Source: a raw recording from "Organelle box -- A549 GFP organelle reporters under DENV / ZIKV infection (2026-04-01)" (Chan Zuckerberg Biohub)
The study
Live A549 human lung adenocarcinoma cells, each well carrying one GFP-tagged organelle marker (SEC61B, TOMM20, EEA1 or CLTA), were imaged in 3D on a spinning-disk confocal, in uninfected, Dengue-virus-infected and Zika-virus-infected wells.

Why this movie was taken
It is one of 16 Zika fields (wells B5 and B6) with the TOMM20 marker, collected alongside Dengue and uninfected fields for comparison; nobody chose it for what it shows. This field is from well B5. Left panel: GFP-tagged TOMM20, marking the mitochondrial outer membrane, as a maximum projection that may not span the cells' whole depth (gamma 0.7; the brightest parts can saturate). Right panel: label-free phase of the same field, one plane. There are 4 frames, at 0, 6, 12 and 18 h after the first; filming began a few hours after virus was added, exact delay and dose not given. Scale 0.352 µm per pixel. No channel reports which cells are infected. Cells can move, divide or detach unseen between frames, and bleaching, drift and focus were not corrected. Fields of one well may overlap and are not independent replicates.

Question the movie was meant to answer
Do the mitochondria, and the number, shape and arrangement of the cells, change over 18 h in a Zika-virus-exposed well, and if so how?

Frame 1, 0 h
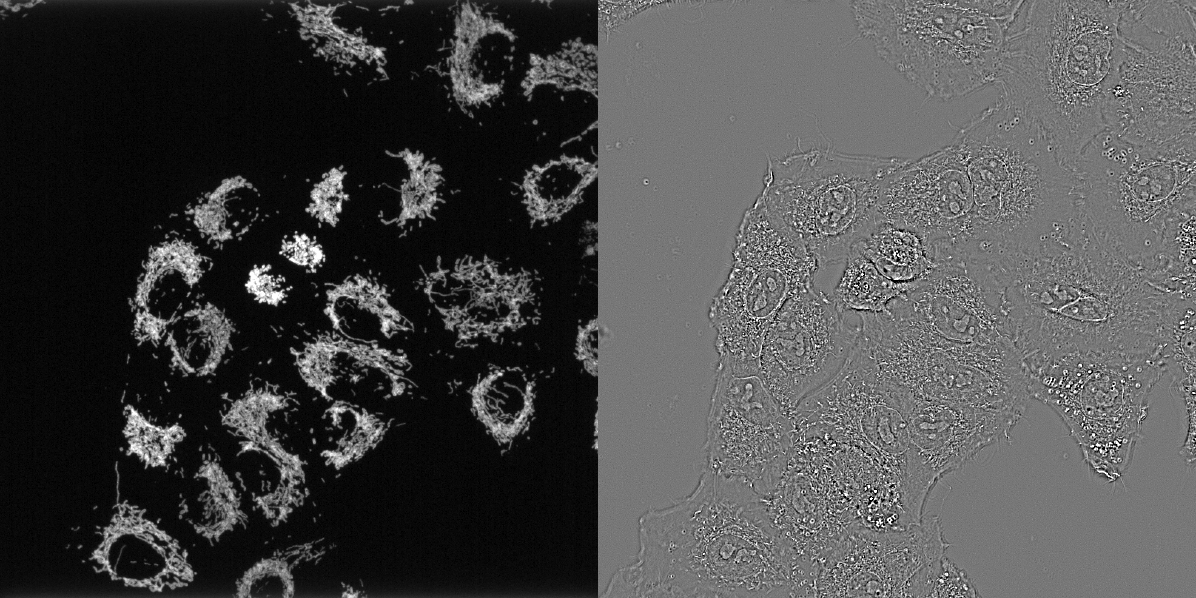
These A549 lung epithelial cells grow as a spread, loosely joined sheet with free edges, and each carries a mitochondrial network that is continually remodelled by fusion and fission and moved along microtubules. TOMM20 is a receptor of the outer-membrane import complex, so its GFP tag outlines each mitochondrion but does not report membrane potential or respiration. Zika virus replicates on remodelled ER, which contacts mitochondria, and the outer membrane also carries MAVS, which relays viral RNA sensing. Other studies report both fragmented and elongated mitochondria in flavivirus infection, depending on the cell type [PMC7785723], so either could appear here.

A little over twenty cells are in view, and most look healthy: flat, with clear nuclei and nucleoli, and with tubular mitochondria gathered in rings or one-sided crescents around the nucleus, a few threads reaching outward. One large cell holds two closely pressed nuclei inside a single extensive network, so it is probably binucleate. Two neighbouring cells differ, being small and compact in phase with short, densely packed mitochondria nearly twice as bright as the typical network. They are probably daughters of a recent division, since mitochondria normally fragment in mitosis; early stress is an alternative. Their brightness probably needs high TOMM20-GFP expression, because a maximum projection does not add up label stacked by rounding. A few cells hold many refractile granules or vacuoles, yet one at the free edge keeps a tubular ring. Nothing here identifies infected cells, and with virus already present for hours, this is not an uninfected baseline.

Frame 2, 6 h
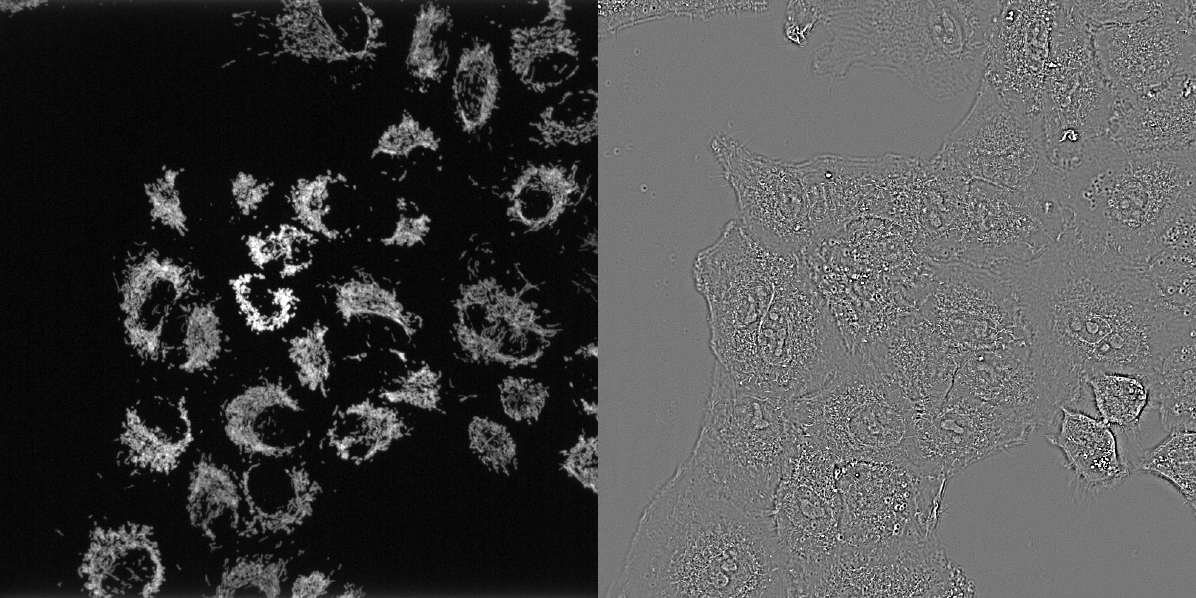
The cells are dividing and respreading rather than dying. The two compact cells have flattened, and their mitochondria have opened from tight clusters into loose rings and crescents around the nuclei, which favours recent division over a terminal stress response. Yet these mitochondria stay short, beaded and very bright, although mitochondria usually re-fuse within a few hours of mitosis, so lasting stress or infection remains possible.

At the free edge, two small, phase-bright cells now sit where the granular, vacuolated cell was. They are probably its daughters, which would mean the vacuoles did not stop it cycling. Their mitochondria are dense but no brighter than their neighbours', so rounding alone probably does not explain the first pair's brightness; inherited high TOMM20-GFP expression is likelier.

More cells are in view, from division, migration or both. Several have fewer long threads and more compact networks, while others keep tubular crescents and rings. With such mixed shapes and more crowding, this modest shortening cannot be assigned to Zika.

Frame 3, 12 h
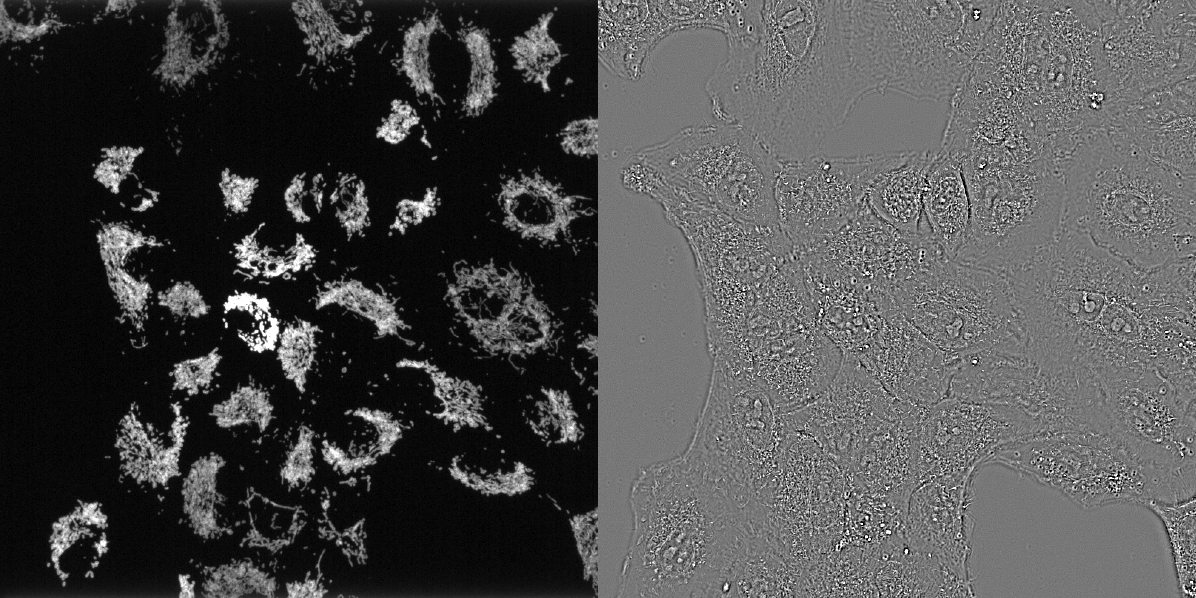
The sheet is still dividing and spreading, with no clear cell loss. Cell-free space has fallen from about 28 to 17 per cent of the field, mainly because a thin lamella from the cells above has bridged most of the upper gap and the upper corner of the left border has pushed outward; the rest of that border has hardly moved. The small phase-bright pair at the lower free edge has flattened, one cell stretching along the border with a crescent of mitochondria, which strengthens the reading that they were daughters. Beside the upper gap, two compact neighbours with facing mitochondrial arcs now sit where one crescent-bearing cell was, probably another division.

The two bright neighbours have diverged. The upper has regained threads and small loops, so its network is probably re-fusing. The lower holds thick, separate, even brighter clumps, which mitosis hours ago no longer explains well; organelle stress, TOMM20 overexpression or infection could, though saturation hides detail.

Near the lower border, two flat cells show sparse, thin, branching networks where a dense ring lay around a vacuolated cell's nucleus. Together they carry about as much TOMM20 signal as that ring did, as two daughters sharing one inherited network would, though the lineage was not seen and a neighbour's remodelled network remains possible. Fragmented, tubular and sparse states coexist, so no shared Zika response is evident.

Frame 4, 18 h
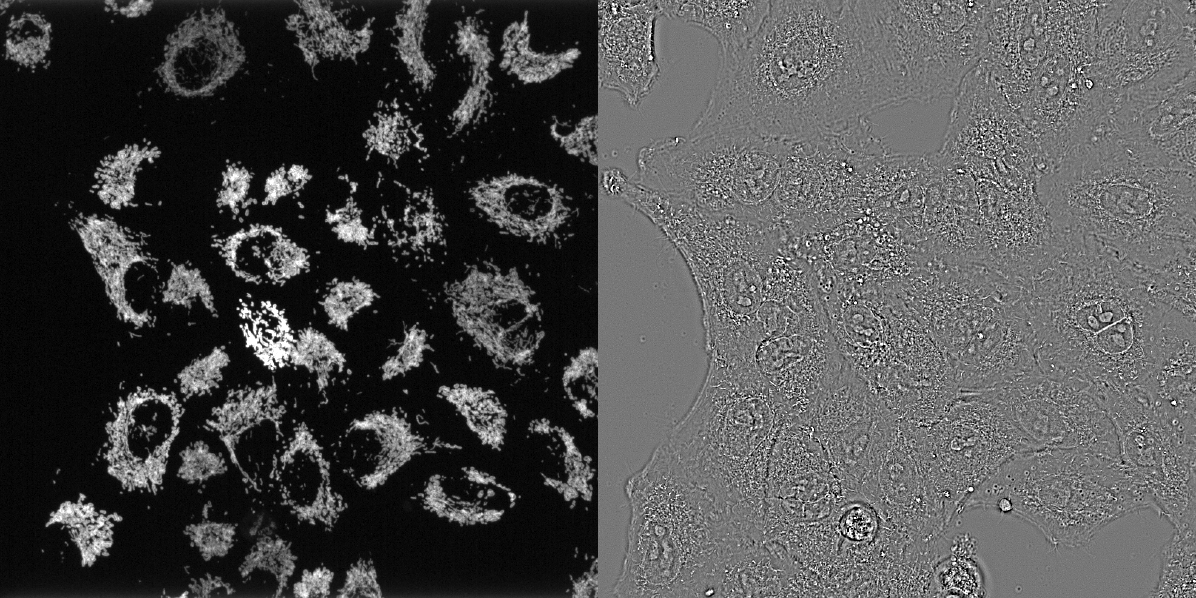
The sheet keeps spreading into the remaining gaps, but probable cell death now appears. Near the lower border, two cells have rounded into phase-bright, granular bodies. One, about 12 µm across, lies where a vacuolated cell held a sparse, thin network; that network is gone, leaving only a faint, blurred TOMM20 haze. In other fields of this experiment, including an uninfected one, rounded dividing cells are wider, about 18 µm or more, and keep sharply resolved mitochondria in the same projection. The small size, rough contents and lost network therefore favour a dying, shrunken cell over mitosis, although part of the signal may have risen out of the projected depth. The second body sheds granular material at the free edge close to where the other sparse network has also vanished, so it may be that cell; the ordinary network beneath it probably belongs to a flat neighbour.

The brightest cell's clumps have opened into separate rods and short threads, which argues against irreversible collapse and suggests saturation and crowding exaggerated the clumping; its persistent brightness favours high TOMM20-GFP expression. Its upper partner, if followed correctly, now has a ring around the nucleus only slightly brighter than its neighbours' networks. Elsewhere, several crescents have become rings, while a cell just below the narrowed upper gap holds scattered, short mitochondria.

The large binucleate cell still keeps its two nuclei pressed together within one network. Mitochondrial states stay mixed, and without an infection marker neither they nor the deaths can be assigned to Zika.

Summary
A549 cells maintain a mitochondrial network by balancing fusion, fission and transport along microtubules, while growing and spreading as an epithelial sheet. TOMM20-GFP shows the network's shape and position, not its function.

At 0 h, most cells held tubular rings or crescents around the nucleus, with a few outlying threads. Two compact, very bright neighbours had dense, short mitochondria. By 6 h they had flattened, and a small phase-bright pair, probably daughters, had replaced a vacuolated cell at the free edge. Several networks had become more compact.

By 12 h the edge pair had spread, another probable division had appeared beside the upper gap, and a lamella had bridged most of that gap. The brightest cell held thick clumps, and two sparse, thin networks, perhaps those of two daughters, appeared near the lower border.

By 18 h those clumps had opened into rods, and several crescents had become rings. One cell had scattered short mitochondria. Two cells had rounded near the lower border, and both sparse networks were gone. Growth dominated, with limited probable death near the end.

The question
The movie answers this partly. It shows change clearly, but not its cause. Between 0 and 18 h, networks in view rose roughly from the low twenties to about forty, counting cut-off edge cells, through probable divisions and perhaps migration. Cell-free space fell from about a third of the field to about a tenth. Many networks became more compact (median area about 20 per cent smaller) and, by eye, had fewer long threads at 6 and 12 h than at 0 h, but tubular rings persisted at 18 h. No uniform fragmentation, elongation or collapse appeared. An uninfected field from the same experiment also gained networks, lost more than half of its open space and showed a similar fall in network area, so growth and crowding can explain most of this without virus. The rounding at 18 h looks more like death than mitosis, but one or two cells cannot show a Zika effect. One control field is not a matched test, no marker reports infection, and six-hour gaps make lineages uncertain.

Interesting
1. The two brightest neighbours, probably sisters, diverged: one regained threads by 12 h and was only slightly brighter than its neighbours by 18 h, while the other stayed very bright and held clumps, then rods. They may differ in TOMM20-GFP dose, stress or infection. Confidence is moderate for divergence, low for cause. Frequent unsaturated imaging, then staining for viral envelope protein and endogenous TOMM20, would test this.

2. The large cell with the extensive tubular network keeps two nuclei in all four frames, without dividing visibly. Since it was already binucleate at 0 h, the event that made it so came before filming; failed cytokinesis or cell fusion could produce this, and low crowding or a larger cytoplasm could favour its long tubules. Confidence is fairly high for two nuclei, low for the link. DNA and membrane labels, compared across ploidy and cell area, would test it.

3. Sparse, thin networks at 12 h lay where a cell had rounded and lost its resolved mitochondria by 18 h, and a second body lay close to the other sparse network. Together the sparse pair carried about the TOMM20 signal of one earlier ring, so they may be daughters of a poorly stocked, vacuolated cell that both died. Confidence is moderate for death of the first, low for the second and for lineage. Full-depth imaging every ten minutes with DNA, caspase and viral reporters would test this.

